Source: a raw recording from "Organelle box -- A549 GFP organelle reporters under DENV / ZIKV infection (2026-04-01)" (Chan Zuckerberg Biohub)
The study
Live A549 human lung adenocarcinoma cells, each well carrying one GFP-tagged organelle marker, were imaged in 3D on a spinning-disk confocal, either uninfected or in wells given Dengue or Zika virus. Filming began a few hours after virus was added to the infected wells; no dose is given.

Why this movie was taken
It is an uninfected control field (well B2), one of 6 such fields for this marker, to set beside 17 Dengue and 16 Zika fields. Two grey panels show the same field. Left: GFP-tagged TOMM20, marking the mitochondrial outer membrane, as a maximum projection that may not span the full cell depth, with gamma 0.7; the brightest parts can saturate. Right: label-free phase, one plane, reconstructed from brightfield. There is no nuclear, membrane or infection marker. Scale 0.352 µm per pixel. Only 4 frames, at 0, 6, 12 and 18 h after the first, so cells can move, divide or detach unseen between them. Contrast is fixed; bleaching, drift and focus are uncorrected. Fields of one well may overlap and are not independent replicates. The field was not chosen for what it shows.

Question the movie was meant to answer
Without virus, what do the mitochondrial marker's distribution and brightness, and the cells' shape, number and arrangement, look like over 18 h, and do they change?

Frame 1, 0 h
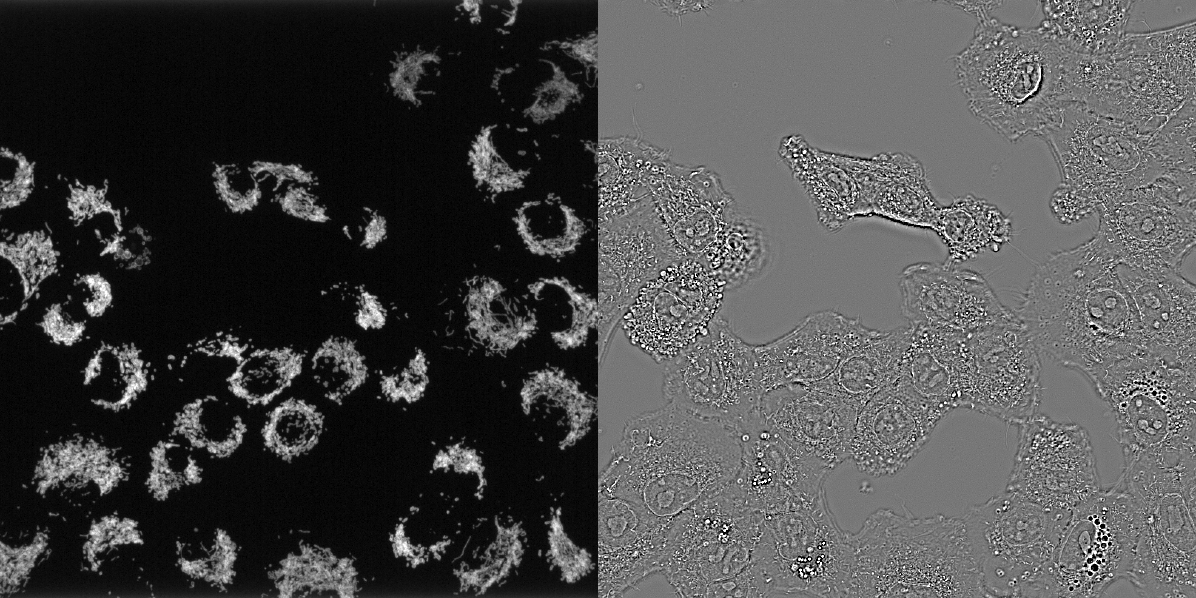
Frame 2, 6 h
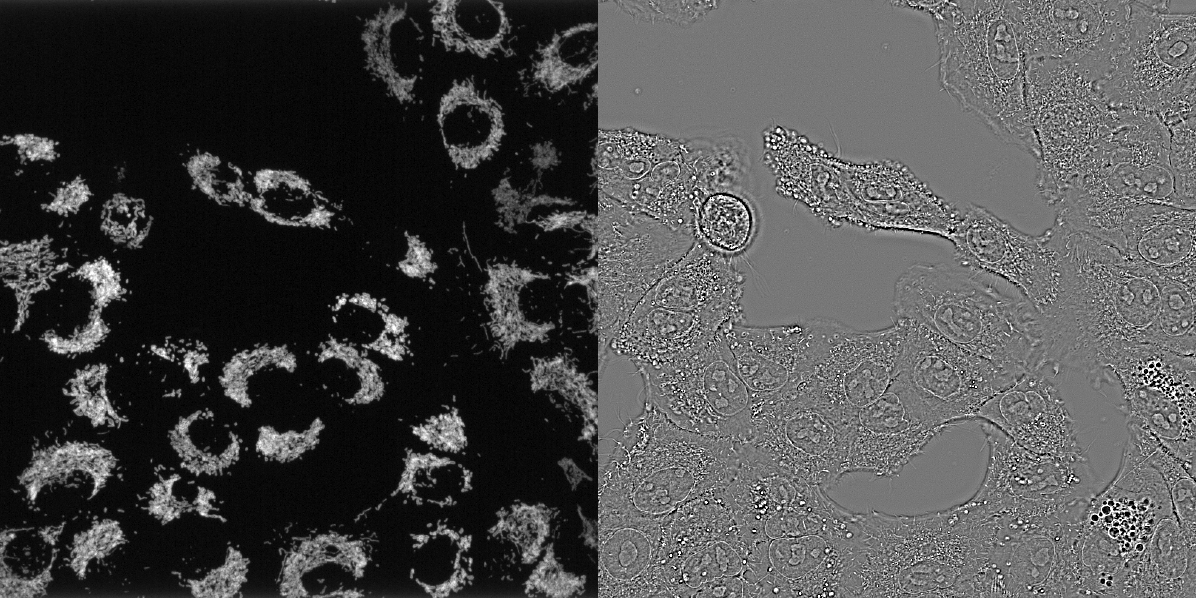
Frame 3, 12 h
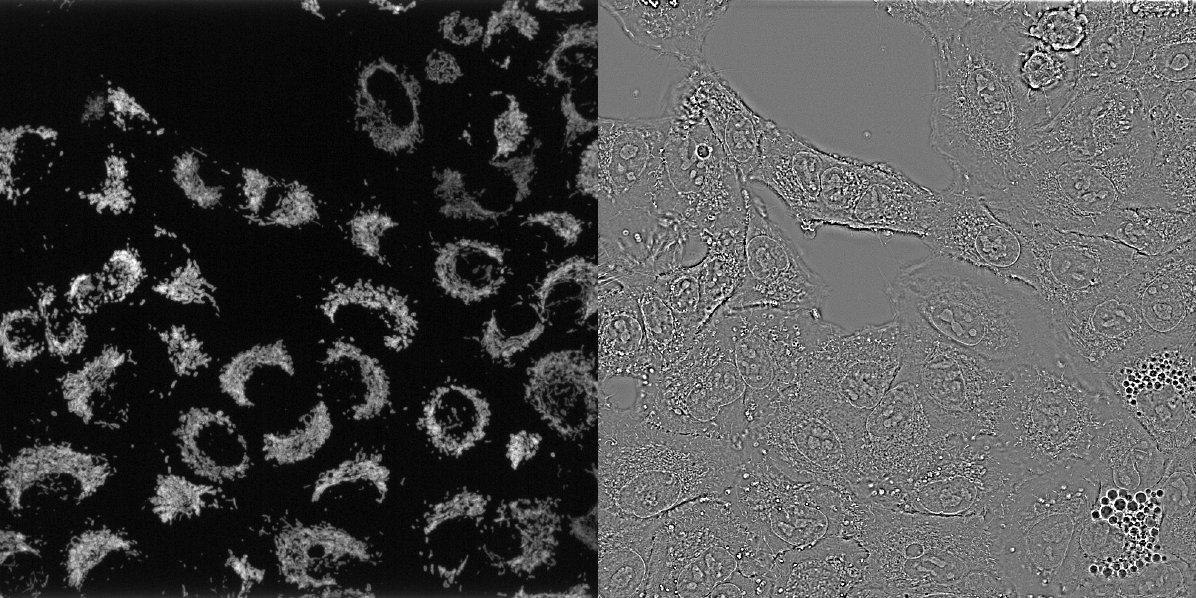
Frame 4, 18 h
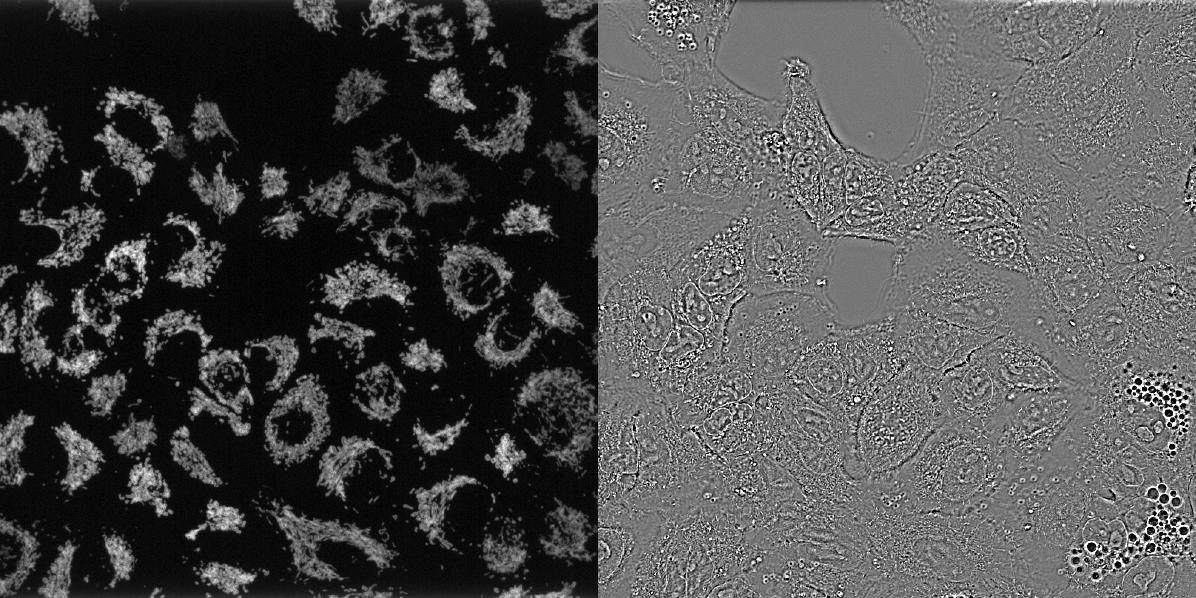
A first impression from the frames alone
Large vesicles enlarge over 18 h in two surviving uninfected cells. Frames: both cells keep clusters of sharp-rimmed, high-contrast vesicles in all four frames. The largest vesicles widen (earlier measurements: about 1.7 to 2.8 µm in the lower cell and 1.2 to 2.3 µm in the upper), and by 18 h the clusters also spread over more of each cell. Most neighbours under the same conditions show nothing similar. Established knowledge: epithelial cells can accumulate lipid droplets that grow by fusion or lipid transfer, or swollen endolysosomes, and A549 cells can hold lamellar-body-like organelles. Inference: a minority of cells may be in a distinct, tolerated storage or vacuolating state. This matters for the control because flaviviruses are reported to alter lipid droplets and membranes, so such a cell in an infected well could be misread as a viral effect.

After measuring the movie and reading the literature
Rare uninfected cells show widening round vesicles
In one uninfected field of lung cancer cells, both of the two cells with large dark-looking vesicles showed wider vesicles after 12 to 18 hours in the single focal plane available, but whether the vesicles truly grew in volume, and what they contain, was not tested.

What could not be tested comes first. Real growth needs the phase z-stack and identity needs a lipid or lysosome stain; neither is available. What follows is one plane, two cells, four times.

Two A549 cells at the right edge of this uninfected field carry packed round bodies beside the nucleus in all four frames, while most neighbours, judged by eye, show only fine granules. TOMM20 is weaker at the body centres than around them, as expected of space-filling bodies, although TOMM20 is a maximum projection and phase is a single plane.

In 2 of 2 cells the bodies become wider in that plane. The largest five average 1.60 µm at 0 h and 2.66 µm at 18 h in the upper cell; 2.09 µm, then 3.68 µm at 12 h and 3.36 µm at 18 h in the lower. Bodies of at least 2 µm go from 0 to 12 and from 3 to 21. The change is not steady: the upper cell's largest bodies are unchanged to 6 h, and the lower cell levels off after 12 h. By 18 h the lower cluster is in two clumps, so its identity as one cell is less safe.

The single plane could have produced some or all of this. The one comparable cell elsewhere, in a Dengue well, has largest-five means of 2.38, 2.80, 1.60 and 1.64 µm and mixes bright and dark bodies in one frame. That looks like a change of plane, and it is as large as the effect here. Agreement between two cells and persistent dark polarity favour real enlargement, at about 70%.

Content is close to even. Dense structures appear bright and these bodies dark, and in a simulation with assumed optics an in-focus watery sphere is dark and an in-focus droplet bright. But that simulation also turns out-of-focus droplets dark, and the strong measured rims fit them better than watery spheres. A "tolerated storage state" is not demonstrated; the cells simply remain attached with TOMM20 signal.

Growth repeats in 0 of 5 other movies. Similar cells are absent from 3 other fields of the same well and 1 Zika field, and present in 1 Dengue field. The practical caution stands: such cells occur without virus, so one in an infected well is not by itself a viral effect.

The record mentions none of this. The nearest paper opened, PMC5085087, reports enlarging lipid inclusions in uninfected A549 over days to weeks. What remains new is small: two single cells followed for 18 h.

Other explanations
1. Lipid droplets rather than vacuoles, about 45% for identity: see above; no stain, so not separable here.
2. Focal-plane change as the main cause of the apparent growth, about 25%. For: one plane; the DENV1_2 cell changes size and contrast between frames and mixes bright and dark bodies in one frame; fine texture rises 12% at 18 h. Against: two cells agree, dark polarity persists.
3. Fusion alone, under 10%: count and in-plane volume both rise, but one plane cannot exclude it.
4. Different cells at successive times: about 5% for the upper cell, about 10% for the lower to 12 h. At 18 h the lower cluster and its TOMM20 form two clumps, so division or a share with a neighbour is not excluded.
5. Early stage of vacuolating death, about 5-10%: cells are still attached with TOMM20 signal at 18 h; no viability marker, and filming ends.
6. Light damage or culture stress: not testable. Virus: none was added to this well.

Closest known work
Nearest, PMC5085087 (opened in passages): A549 in Ham's F12 gain lipid inclusions in number and size, in more than half of the monolayer at day 18; multilamellar bodies in 90 of 164 cells by electron microscopy in long-term culture. Same: uninfected A549 with enlarging vesicles in part of the cells. Differs: days to weeks, stained, populations. Left as new: only that two single cells were followed over 18 h without label.
PMC9267113 (opened in passages): fluid-filled vacuoles in A549 under jaspine B, with macropinocytosis and cytotoxicity. Differs: drug-induced.
PMC6922317 (opened in passages): holotomography of lipid droplets and drug-induced endocytic structures over hours. Differs: calibrated 3D index, perturbation.
PMC5118789 (opened in passages): lipids have higher index than cytoplasm; oleic acid raises droplet number and volume in hepatocytes.
PMC11166935 (opened in passages): label-free droplet accumulation in SARS-CoV-2 infection, U2OS.
PMC7781920, PMC9604479, PMC7662613: only search openings seen, not opened.

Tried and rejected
Not possible: phase z-stack, dyes, other marker wells, all 39 fields (5 other movies opened). Early detector runs gave no output or stopped early. In a check my split of the two cells cut off most of the lower cell at 0 h (n = 2), which exaggerated its growth; corrected in a check and not used. Whole-field counts mix in granules, debris and cell edges, and were not checked one by one; in a check bodies of at least 2 µm in the DENV field fall 14/11/11/8 and in the ZIKV field go 2/2/3/11. The first simulation was cut by time; a check is complete but assumes apertures, wavelength and regularisation. My first version put real enlargement at 85% and vacuoles at 55%; both are lowered because of the DENV cell and the rim-to-core ratio.

